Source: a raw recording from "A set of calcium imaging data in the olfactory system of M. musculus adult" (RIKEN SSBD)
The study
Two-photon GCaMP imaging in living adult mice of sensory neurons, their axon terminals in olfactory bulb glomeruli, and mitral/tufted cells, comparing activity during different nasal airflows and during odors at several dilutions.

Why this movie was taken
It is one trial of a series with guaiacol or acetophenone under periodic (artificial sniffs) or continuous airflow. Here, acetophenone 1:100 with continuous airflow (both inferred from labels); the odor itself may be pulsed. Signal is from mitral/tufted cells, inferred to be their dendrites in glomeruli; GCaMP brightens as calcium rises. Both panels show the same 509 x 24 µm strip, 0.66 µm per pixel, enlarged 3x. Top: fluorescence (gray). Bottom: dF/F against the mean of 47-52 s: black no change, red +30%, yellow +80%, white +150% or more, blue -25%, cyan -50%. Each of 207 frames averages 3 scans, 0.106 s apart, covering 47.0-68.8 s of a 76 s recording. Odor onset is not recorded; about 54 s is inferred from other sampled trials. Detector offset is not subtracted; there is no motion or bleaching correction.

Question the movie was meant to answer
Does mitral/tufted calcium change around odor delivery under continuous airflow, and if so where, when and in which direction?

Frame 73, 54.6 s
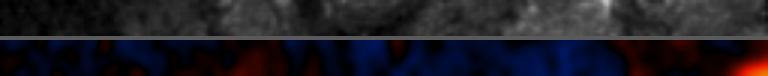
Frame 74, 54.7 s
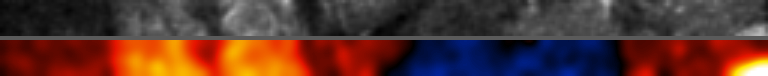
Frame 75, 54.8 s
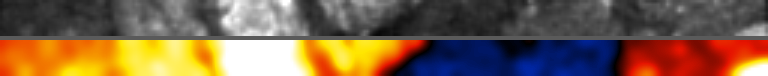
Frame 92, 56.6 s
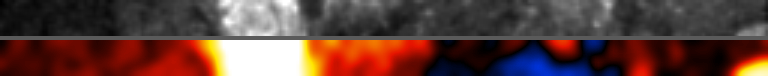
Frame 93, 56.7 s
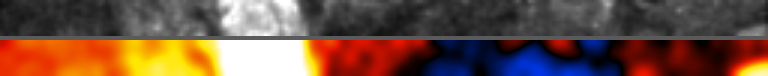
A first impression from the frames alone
A 0.6 s rhythm appears only during the response although the trial is labelled continuous airflow. Seen: about ten cycles of mitral/tufted calcium from 54.6 to 60.8 s, with no such cycle before onset and no large cycles after 61 s. Known: sensory neurons respond to both odor and airflow, and matched periodic-airflow trials already cycle in clean air. Inference: odor pulses carried in steady flow are simplest. The less expected alternative is that steady odor unmasks a weak breathing or pressure rhythm that is invisible without odor, or that the bulb produces a rhythm near that period itself.

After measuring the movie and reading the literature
Bulb rhythm follows a 0.6-second stimulus clock
During odor under steady airflow, mouse olfactory bulb output dendrites brighten and dim ten times, about once every 0.60 seconds; the same ten cycles appear in all five trials examined, including two with artificial sniffs, so the odor was most likely delivered in pulses by the apparatus.

The deciding tests cannot be run: there are no valve, flow or breathing records. One measurement also goes against a rhythm seen 'only during the response'. Dim outer tissue keeps a weak 0.6 s component after odor in 3 of 3 continuous trials, so a small residual drive or lingering pulsed odor is possible.

The large rhythm is real. In this trial, labelled continuous airflow, mitral/tufted dendrites show ten calcium cycles from 54.98 to 60.43 s, 0.602 s apart, with 13 ms jitter. All 8 measured regions cycle, including two that dim at onset; in the outer partner tuft the swing is 1.4 times the mean response. In-plane shifts are at most about 0.11 pixel and regions peak at different phases, so movement does not explain it. Averaging three scans per frame could blunt but not create the cycles.

What sets the period? All 5 trials opened, with acetophenone or guaiacol and continuous or periodic flow, give ten cycles at 0.596-0.602 s with 13-18 ms jitter; 39 of 40 region-trials cycle. In the 2 periodic trials, artificial sniffs of clean air already produce this period, so it belongs to the apparatus. In 3 of 3 continuous trials the pooled clean-air rhythm is 2-5% of the periodic one and not above noise. Strongest-tuft lag after onset is 0.229 and 0.231 s in the continuous acetophenone trials and 0.221 and 0.238 s in the periodic ones. Onset is itself the first cycle, so this agreement is supportive rather than independent.

The simplest inference is that the odor is pulsed at 0.6 s while the carrier stream stays steady. This would remove rhythmic airflow but keep rhythmic odor, a sensible control for a study separating airflow sensing from smell. The first reader preferred this reading, and the counts support it; the cause itself is untested. Breathing or a bulb-made rhythm would not be expected to match the sniff clock and stop after ten cycles in 5 of 5 trials. Residual pressure pulsation on the same clock is the main surviving rival, helped by the weak post-odor component, and it too would be an apparatus effect.

None of this is new in kind. Mouse mitral/tufted cells follow odor pulses at 2 Hz and above (PMC9145232), and in rats continuous clean nasal flow produced no slow rhythm (PMC3027679). The likely source, Iwata et al. 2017, was identified only through a citation and not read; the file name suggests that it plots these trials. Valve records would decide, and I expect them to show 0.6 s odor pulses.

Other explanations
1. Residual pump or pressure pulsation on the same clock, modulating a steady odor: about 9%. FOR: same period; weak post-odor component in outer tissue, 3 of 3 continuous trials. AGAINST: pooled clean-air rhythm at most about 5% of periodic and not above noise in 3 of 3 continuous trials; the airflow-sensitive bright tuft peaks at 0.51-0.52 s during continuous-flow acetophenone, not at its airflow lag of 0.25-0.26 s. Effects of flow on odor concentration alone cannot be excluded.
2. The animal's breathing unmasked by odor: about 1%. AGAINST: same 0.6 s period in 5 of 5 trials and equal to the artificial sniff period; a study of freely breathing anaesthetized mice reports 2.8±0.5 Hz, not 1.67 Hz. The animal's state here is not recorded.
3. A bulb-made rhythm released by odor: about 1%. AGAINST: same period for two odors and exactly 10 cycles in 5 of 5 trials.
4. Movement: below 1%. Shifts at most about 0.11 px in the main movie, and regions peak at different phases. Focus shifts along depth were not measured.
5. Projection, averaging or excerpting: below 1%. Each frame averages 3 scans (0.106 s), about 5.7 frames per cycle; averaging can blunt peaks, not make a rhythm. Aliasing of an 7.8 Hz signal (for instance pulse) would need swings of order 100% that survive 3-scan averaging and slow GCaMP, and the same alias in every trial; implausible by inference, untested at the raw 28 Hz. The excerpt (47.0-68.8 of 76 s) cannot create it, but limits the clean-air baseline to about 7.5 s.

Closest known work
Nearest opened: PMC9145232 (Dasgupta et al.; passages read): mitral/tufted cells of anaesthetized mice couple to odor pulses at 2 Hz up to 20 Hz. Same: output cells follow pulsed odor. Different: electrophysiology in breathing animals, known valve times, no imposed steady nasal flow. Left as new: nothing in kind, only glomerular dendrite calcium under a steady nasal stream, which the unread source paper probably contains.
PMC3027679 (nasal flow rate in rats; passages read): continuous deodorized nasal airflow never produced a slow rhythm, breathing-modulated flow did. Same: no clean-air rhythm under steady flow. Different: rat, field potentials, no pulsed odor in those tests.
PMC8127944 (plume dynamics; passages read): mitral/tufted glomerular calcium under fluctuating plumes, response power mostly in the plume frequency range. Different: natural plumes, animals sniffing for themselves.
PMC7378796 (respiration locking; passages read): sniff-locked calcium signals in the bulb; cites Iwata et al. 2017.
PMC6597857 (artificial inhalation with two-photon imaging; not opened, abstract): related preparation, single inhalations.

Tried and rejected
Movement by image registration: too small (first attempt failed on a library option). Hidden clean-air rhythm under continuous flow: single regions borderline (far-end patch in main movie p=0.05; outer p=0.03 and far p=0.05 in the guaiacol trial), but pooled over regions not above noise in 3 of 3 trials. Breathing peak in residual image motion: none convincing in continuous trials; periodic trials show one at 1.63-1.68 Hz, probably sniff-linked signal. Analysing odd and even frames separately gave the same period, but an alias around the frame rate would also survive this, so I do not use it as evidence. An earlier peak count in Acp_3 (11 peaks, 0.148 s jitter) included a pre-onset clean-air peak; limited to the odor it is 10 peaks and 14 ms. Literature searches for an odor-triggered bulb rhythm near 0.6 s found none in the titles and abstracts returned.

